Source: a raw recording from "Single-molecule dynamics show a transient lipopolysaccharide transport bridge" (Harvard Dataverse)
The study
The authors use TIRF microscopy, which lights only the side of each cell next to the coverslip, to film single dye-labelled subunits (LptA, B, C, D or E) of the machine that carries LPS from the inner to the outer membrane. The bacteria are inferred to be live Escherichia coli.

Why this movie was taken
It is one of many recordings, made with and without arabinose. Grey spots are labelled LptB, the cytoplasmic ATPase of the inner-membrane complex (subunit inferred from strain numbers; tag and dye unknown). The cells carry an arabinose-inducible LptC-LptA fusion, induced here according to the file name (dose unknown). No stimulus during filming. Single panel, no cell outlines: 150 frames, 0.50 s apart, 0 to 74.8 s, the start of a 200 s recording. The crop is a spot-rich 30.7 µm square, 0.080 µm per pixel, lightly smoothed and background-subtracted, with fixed contrast that saturates the brightest objects and no bleach or drift correction. Spots may also vanish by bleaching, blinking or leaving the lit zone; some may be dye on the glass. Brightness and spot counts cannot be compared between movies.

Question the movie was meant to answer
How do labelled LptB spots behave, and how long do they last, when the LptC-LptA fusion is induced?

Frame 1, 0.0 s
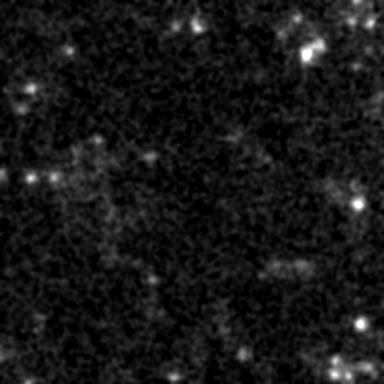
In these cells, LptB should be powering LPS export: two LptB subunits sit under the inner membrane on LptF and LptG, and their ATP hydrolysis drives LPS out of that membrane. From other work, LPS then passes through LptC onto a periplasmic bridge of LptA and reaches LptD-LptE, which inserts it into the cell surface. LptB never touches the outer membrane, so a complete bridge should hold it nearly still, because outer-membrane proteins barely move, whereas an unbridged complex could diffuse along the inner membrane. The induced LptC-LptA fusion joins two links of that bridge covalently. It might stabilise bridges or compete with native LptC and disturb them, and LptB motion and persistence are the readout.

At the start, labelled LptB appears as sparse compact spots, some alone and some grouped within a few micrometres, as expected if several complexes share a cell. One faint elongated patch, about 4 to 5 µm long, has the dimensions of an E. coli cell and probably reflects LptB moving too fast to resolve, out-of-focus label or autofluorescence. The compact spots are candidates for slow or anchored complexes, though the brightest may hold several dyes or be dye on the glass. A single frame cannot show mobility or lifetime.

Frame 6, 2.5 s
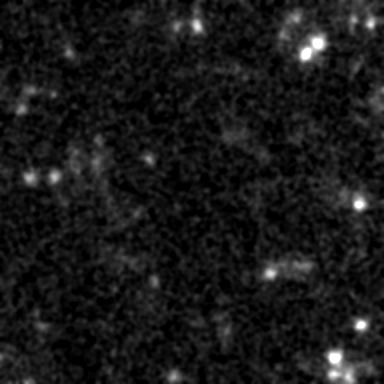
LptB seems to occupy two mobility states here. In the cell-sized patch the signal redistributes between frames, gathering toward one end at 0.5 s and spreading again, so static autofluorescence is a poor sole explanation. From about 1.0-1.5 s a compact spot appears at the opposite end and brightens to 2.5 s. The smear keeps its strength and the patch gains roughly a fifth more signal, so the spot adds label and does not simply gather it from the smear. It also lies toward the patch's flank. The smear is probably mobile LptB, unbridged in the inner membrane or free in the cytoplasm; the spot could be a complex slowed at a bridge, a dye recovering from blinking, or a complex entering the lit zone.

In the clustered group, one stationary LptB spot roughly doubles in brightness by 1.5 s, through dye recovery, recruitment or closer approach to the glass. Most other compact spots hold position, as bridge-anchored LptB should, though dye on the glass would too. One isolated spot disappears between 0.5 and 1.0 s without a visible departure track, so bleaching, blinking and release are all possible. Nothing yet isolates the fusion's effect.

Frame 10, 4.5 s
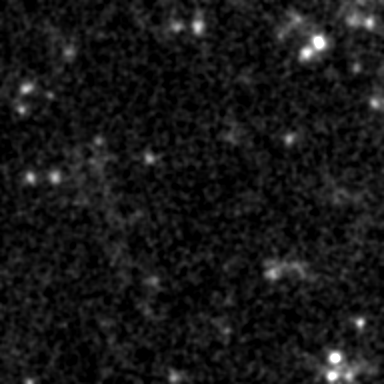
LptB is switching between diffuse and compact states in some cells, which fits complexes being held and released, though dye photophysics can mimic both. The clearest gain is near the field's edge: a diffuse patch present through 3.5 s is joined at 4.0 s by a compact spot that stays put at 4.5 s, probably mobile LptB slowing in a complex or a dye lighting up. Another spot emerges at 4.0 s in a dark area with no approach track, so un-blinking or entry into the lit zone is equally likely.

A clear loss occurs too. A bright, stationary LptB spot at the end of a faint patch keeps a steady brightness through 4.0 s and is gone at 4.5 s in one step, leaving only haze; single-dye bleaching is the simplest reading, but release is not excluded. The spot in the elongated cell holds within about 0.2 µm through 4.0 s, then dims at 4.5 s while remaining distinct, so this complex has not been lost. One member of the brightest pair and another isolated spot dim by 3.5 s without vanishing, suggesting several dyes, perhaps both LptB copies of one complex. Most other spots hold still.

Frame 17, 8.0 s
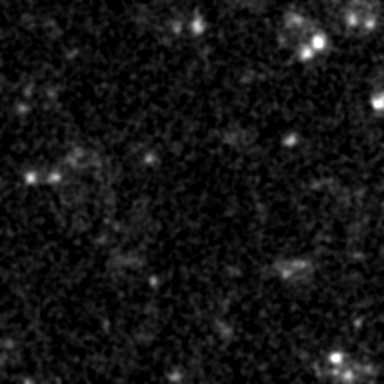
LptB in the elongated cell becomes mobile while staying compact. The same spot jumps about 0.6 µm along the cell between 4.5 and 5.0 s, creeps another half micrometre by 6.5 s, then stops and dims at 7.0-8.0 s without disappearing. A complex that shifts and settles would fit slow diffusion in the inner membrane until it is caught, perhaps at a bridge; it also makes dye stuck to the glass unlikely. The dimming could be blinking or movement away from the lit zone.

One LptB spot in the bright cluster drops sharply between 5.5 and 6.0 s, leaving weak signal, and one in a loose pair fades over about 7.0-8.0 s. Neither leaves an escape track; bleaching or blinking would look like this, though release into fast diffusion could too. Another stationary spot dims, recovers at 7.0-7.5 s and dims again, so a drop in brightness need not mean a complex has come apart. One at the field's edge brightens from 6.0 s, through dye recovery, recruitment or closer approach to the glass. The brightest pair stays fixed.

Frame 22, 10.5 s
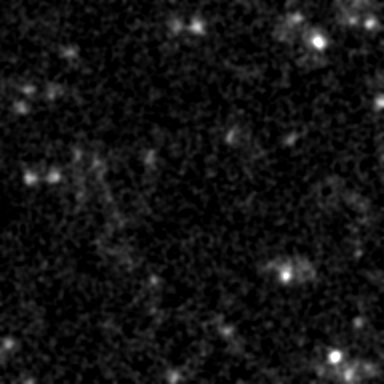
LptB in the elongated cell brightens again exactly where it had dimmed, so the complex probably never left. The spot strengthens from 8.5 s to full brightness by about 10 s without creeping, while mobile-looking signal persists beside it. Return to the same place and the same brightness fits one dye recovering or a complex settling closer to the glass better than a new capture. The complex that was moving a few seconds earlier is now confined, as expected if it has met a bridge.

The opposite change occurs in the bright close pair, where the dimmer spot loses its compact form between 9.0 and 9.5 s. Its neighbour stays fixed, and a haze remains at the vacated site through 10.0 s, then weakens. That haze makes release into a mobile state plausible, but bleaching or blinking that exposes other mobile LptB is not excluded.

An isolated spot that had dropped partway by 8.5 s stays put, so it probably carries more than one dye. Most other spots hold position, and the fusion's effect remains unresolved without the uninduced comparison.

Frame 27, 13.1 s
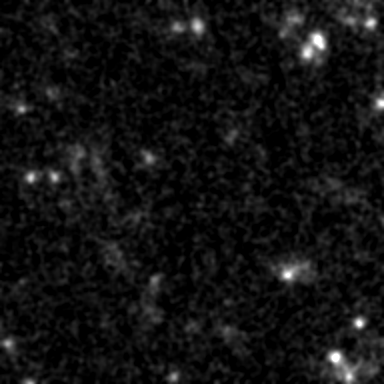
LptB regains a compact, held state beside the bright fixed spot near the field's edge, at the site that lost its compact spot at 9.0-9.5 s. A spot about 1 µm from that neighbour emerges at 11.0 s, strengthens through 12.0 s and stays put to 13.1 s. Either one dye blinked back on or LptB was recaptured at a persisting complex or bridge. Recovery there weakens the case for permanent bleaching.

In the elongated cell, the confined LptB complex keeps its place and brightness while the smear beside it redistributes. It has moved no more than about 0.2 µm since it stopped near 6.5 s. Another weak spot nearly disappears by 11.5 s, then returns brighter, so single on-times can underestimate how long a complex lasts.

Elsewhere, one isolated LptB spot vanishes between 10.5 and 11.0 s without a departure track, and two others fade over 1-2 s. Bleaching and release remain inseparable.

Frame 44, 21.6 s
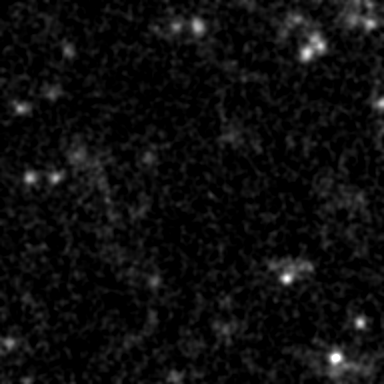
LptB in the elongated cell stays confined through the whole interval, so this complex has now held for about 15 s after its earlier slide along the cell. It shifts only about 0.2 µm, mostly before 16 s, while neighbouring signal keeps redistributing and gathers briefly at the far end at 14.6 and 17.1 s. A change from sliding to confinement fits a complex becoming anchored, perhaps at a bridge. Dye fixed to the glass would not have moved beforehand.

One isolated LptB site is dim by 14.6 s, weakest near 17-19 s, then brightens at the same place by 21.6 s. Its faint residual signal suggests blinking among several dyes at a persisting complex, or LptB exchange there.

Beside the bright fixed spot near the edge, compact LptB gives way to haze by 17.1 s, again consistent with release or bleaching. The brighter member of the brightest pair dims and resolves into two lobes, so it probably held several labelled molecules. The fusion's contribution remains untested.

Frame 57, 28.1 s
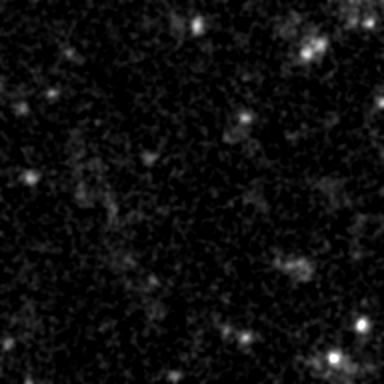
LptB in the elongated cell leaves its confinement, slides along the cell again, and is then lost. The spot weakens at 22.1 s, is absent for one frame at 22.6 s and returns at the same place at 23.1 s. It then moves about 0.6 µm in small steps, dimming at 25.1-25.6 s and brightening at 26.1-26.6 s, before vanishing at 27.1 s. This graded path fits one complex released from an anchor into slow inner-membrane diffusion; its end could be bleaching. The cell-length haze outlasts it, but its axis lies about 1 µm to the side, so it may belong to a neighbouring cell.

The isolated spot beyond that cell nearly disappears at 23.1-23.6 s, then returns brighter at essentially the same place from 25.1 to 28.1 s, through dye recovery or renewed LptB capture at a persisting complex. In another faint cell, compact LptB shows for only about 1.5 s, near 23-24 s.

Near the field's centre, compact LptB emerges at 26.1 s beside a diffuse patch and strengthens in place, as expected if mobile LptB is being captured. Conversely, one member of an isolated pair vanishes in one step between 27.1 and 27.6 s without a track, so bleaching and release remain inseparable.

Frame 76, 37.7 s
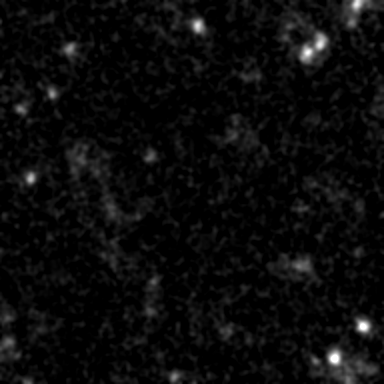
LptB shows another capture-and-loss cycle near the field's centre. The compact spot that emerged at 26.1 s is last clear at 31.7 s and gone by 32.2 s, while haze remains there through 37.7 s. This hold of roughly 5.5 s fits a complex that leaves its anchor and rejoins mobile LptB, although bleaching of one dye over a mobile background would look the same. About 4 µm away, another LptB spot is clear at 28.6-30.6 s and weak and intermittent afterwards, so brief recapture or blinking is possible. A third site, at the end of a faint diagonal patch, keeps a compact LptB spot in place from 28.1 s to 34.7 s, then loses it.

At the field's edge, a weakened LptB site brightens in place to 34.6 s, then leaves only haze by 36.1 s. An isolated spot is almost lost at 34-34.7 s and is back at the same place from about 35 s, better explained by dye recovery or exchange at a persisting site than by permanent bleaching.

The elongated cell regains no clear hold; its LptB stays smeared. The brightest pair and one other bright spot stay fixed, but another bright spot shifts about 0.3-0.4 µm near 30 s, which argues against dye fixed to the glass.

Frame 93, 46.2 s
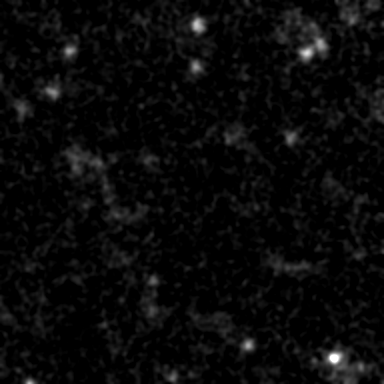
LptB appears again in a place it occupied a few seconds ago. In the diagonal cell whose spot was lost at 34.7 s, signal flickers from 38.7 s, gathers by 40.7 s and sharpens into a compact spot that lasts through 46.2 s. The spot does not stay fixed: it creeps roughly half a micrometre along the cell, while most bright spots elsewhere stay put. A complex on a slowly moving or incomplete anchor would behave this way, though dye recovery could explain the reappearance. Haze persists beside it, as expected if other LptB stays mobile.

In the rod-shaped patch, probably beside the complex followed earlier, LptB gathers toward one end at 39.2 and 44.7 s but spreads again each time, so no lasting hold forms.

One of the bright spots near the edge vanishes in a single step between 38.2 and 38.7 s, leaving neither haze nor track. Bleaching or detachment fits better than release into a visible mobile pool. An isolated spot is lost between 42.2 and 43.2 s. Two others appear clearly at 46.2 s where signal had flashed or flickered earlier, so blinking or repeated capture is possible. The fusion's effect remains unresolved.

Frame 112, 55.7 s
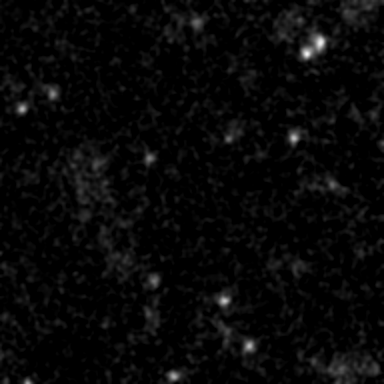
LptB appears to be newly held beside a diffuse patch of label. The patch gathers near the diagonal cell's persistent spot at 47.7 s, then a compact spot emerges about 4 µm from that neighbour at 50.7-51.2 s, weakens to a loose patch at 52.3-52.7 s, and returns brighter within about 0.2 µm through 55.7 s. The return to one site fits a complex docking at a persisting bridge, or one dye blinking. Weak haze remains nearby, so some LptB probably stays mobile.

The brightest LptB spot vanishes in one step between 50.7 and 51.2 s, after staying fixed and roughly steady since about 1.5 s. The haze beside it was already present, so it does not prove release. Loss from a steady level in a single step fits one dye bleaching, or the whole object detaching; several dyes bleaching independently would give intermediate levels.

Elsewhere, two isolated spots are lost by about 54 s, and a third dims in place near 53 s. LptB in the rod-shaped cell stays smeared, without a lasting hold, while the bright close pair stays fixed.

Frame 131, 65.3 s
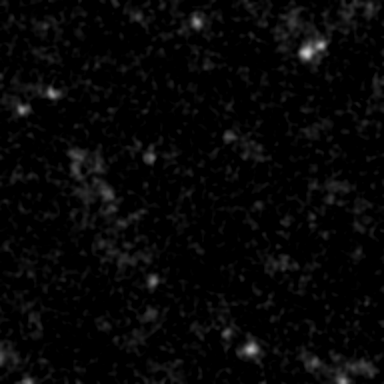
LptB goes through a short capture-like episode in the cell-sized region beside a fixed spot. Haze about 3 µm from that spot sharpens by 58.7 s and stays within about 0.2 µm through 62.2 s. It then loosens into a streak at 63.8 s and weak haze at 65.3 s. Haze both before and after this roughly 4-5 s hold fits mobile LptB docking at a bridge and leaving again, though one dye blinking on and bleaching over mobile label could look the same. The neighbouring spot outlasts it. In the diagonal cell, the compact LptB spot persists and creeps a further 0.4 µm or so, so a long-lived complex need not be motionless.

Three other compact LptB spots are lost: one dims and is gone by 60.2 s, one vanishes in a single step between 60.2 and 60.8 s, and one vanishes by 63.8 s. None leaves a track, so bleaching and release remain inseparable. A new spot appears at the margin of a diffuse patch by 62.2 s and signal is still there at 65.3 s, possibly another capture. One member of the bright close pair dims in place. In the long patch, LptB signal keeps shifting from end to end between frames without a lasting hold.

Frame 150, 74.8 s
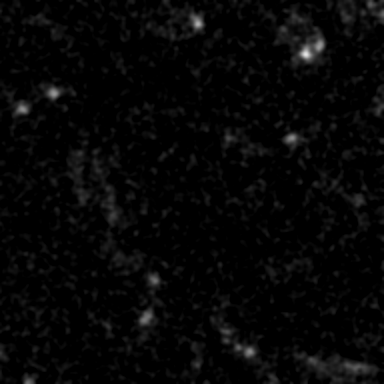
LptB is held again at a site that lost it only seconds ago. About 3 µm from the persistent spot, where the last hold ended, haze sharpens into a compact spot by 66.8 s, is brightest near 71.8 s and stays within about half a micrometre through 74.8 s. A second hold of at least 8 s fits a persisting docking place, perhaps a bridge, though one blinking dye could look the same. The diagonal cell's spot also survives, now nearly 1 µm along the cell from where it sharpened at 40.7 s.

At the field's edge, bright LptB lasts through 70.3 s and is gone by 71.8 s, leaving cell-length haze that was already there, so bleaching and release remain inseparable. An isolated spot vanishes between 69.3 and 69.9 s, and another reappears from 73.8 s at a site that has lit several times before.

The long patch is best read as several neighbouring bacteria: its two parallel lines are each 4-5 µm long, close to one E. coli cell, and lie nearly 2 µm apart. Signal in one line rises as its other end falls, with no such exchange between the lines, so they are probably separate cells with label moving inside each, not the two sides of one membrane. The fusion's effect still needs the uninduced comparison.

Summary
LptB hydrolyses ATP under the inner membrane to drive LPS, from other work, through LptF/G and LptC onto an LptA bridge to outer-membrane LptD-LptE. A complete bridge should hold LptB nearly still, as another transenvelope bridge does to the inner-membrane protein TolA (PMC5852019), while unbridged complexes can diffuse. With the LptC-LptA fusion induced, label appeared as compact spots and as cell-length haze, probably slow and mobile LptB.

In one elongated cell a single compact spot could be followed from 1.5 to 26.6 s: nearly still to 4 s, sliding about 1 µm by 6.5 s, confined to about 0.2 µm until 22 s, then sliding 0.6 µm before vanishing at 27.1 s. Shorter holds followed near the field's centre (26.1-31.7 s) and beside a fixed spot (58-63 s, then 66.8-74.8 s). A diagonal cell held a spot at 28.1-34.7 s and, after a gap, from about 40.7 s to the end, creeping along the cell. Many spots vanished in one step without tracks, including the brightest at 51.2 s, and compact spots fell from about 39 to 16 as the whole field faded, so bleaching is substantial.

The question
The movie answers partly. Most compact LptB spots stay within about 0.2 µm while visible; a minority slide 0.3-1 µm. On-times range from about 1.5 s to over 70 s, with the bright close pair and several isolated sites present at both 0.0 and 74.8 s. These are visible on-times, not binding times, because bleaching and blinking are unseparated, survivors are cut off at 74.8 s, and some may be dye on the glass. Two uninduced recordings show the same mixture of compact spots and hazy rods. Of compact spots present at the start, 53-70% remain at 20 s in four induced recordings against 45-60% in the uninduced, and 23-47% against 26-30% near 74 s. The ranges overlap, so induction is not needed for either state, and no clear effect on persistence shows at this sample size.

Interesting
1. An isolated site lights at 4.0-10.5 s, near 24-25 s, at 28.6-30.6 s, at about 46-59 s and again from 73.8 s. A lasting bridge could be re-occupied, or a dye could blink. Recurrence is clear, its cause uncertain. Test: vary laser power and frame interval, and co-image LptD.

2. Held LptB can move slowly. The elongated cell's spot switched between sliding and confinement, and the diagonal cell's spot crept nearly 1 µm over about 33 s, while several fixed spots moved about 0.1 µm or less. Incomplete bridges or a moving anchor might allow this, and it rules out stage drift. High confidence in the displacement, low in the mechanism. Test: track at faster frame rates, comparing bridge-defective mutants.

3. Haze shifts between the two ends of a cell from frame to frame: in the clearest two cells the ends vary oppositely (correlation about -0.3 to -0.6; background near zero), with little memory after 0.5 s. Inner-membrane proteins diffusing at 0.1-0.4 µm²/s (PMC4276291) would need seconds to cross 2 µm, so some labelled LptB may be free in the cytoplasm. Moderate confidence in the exchange, low in the location. Test: millisecond imaging, cell outlines and unlabelled controls.

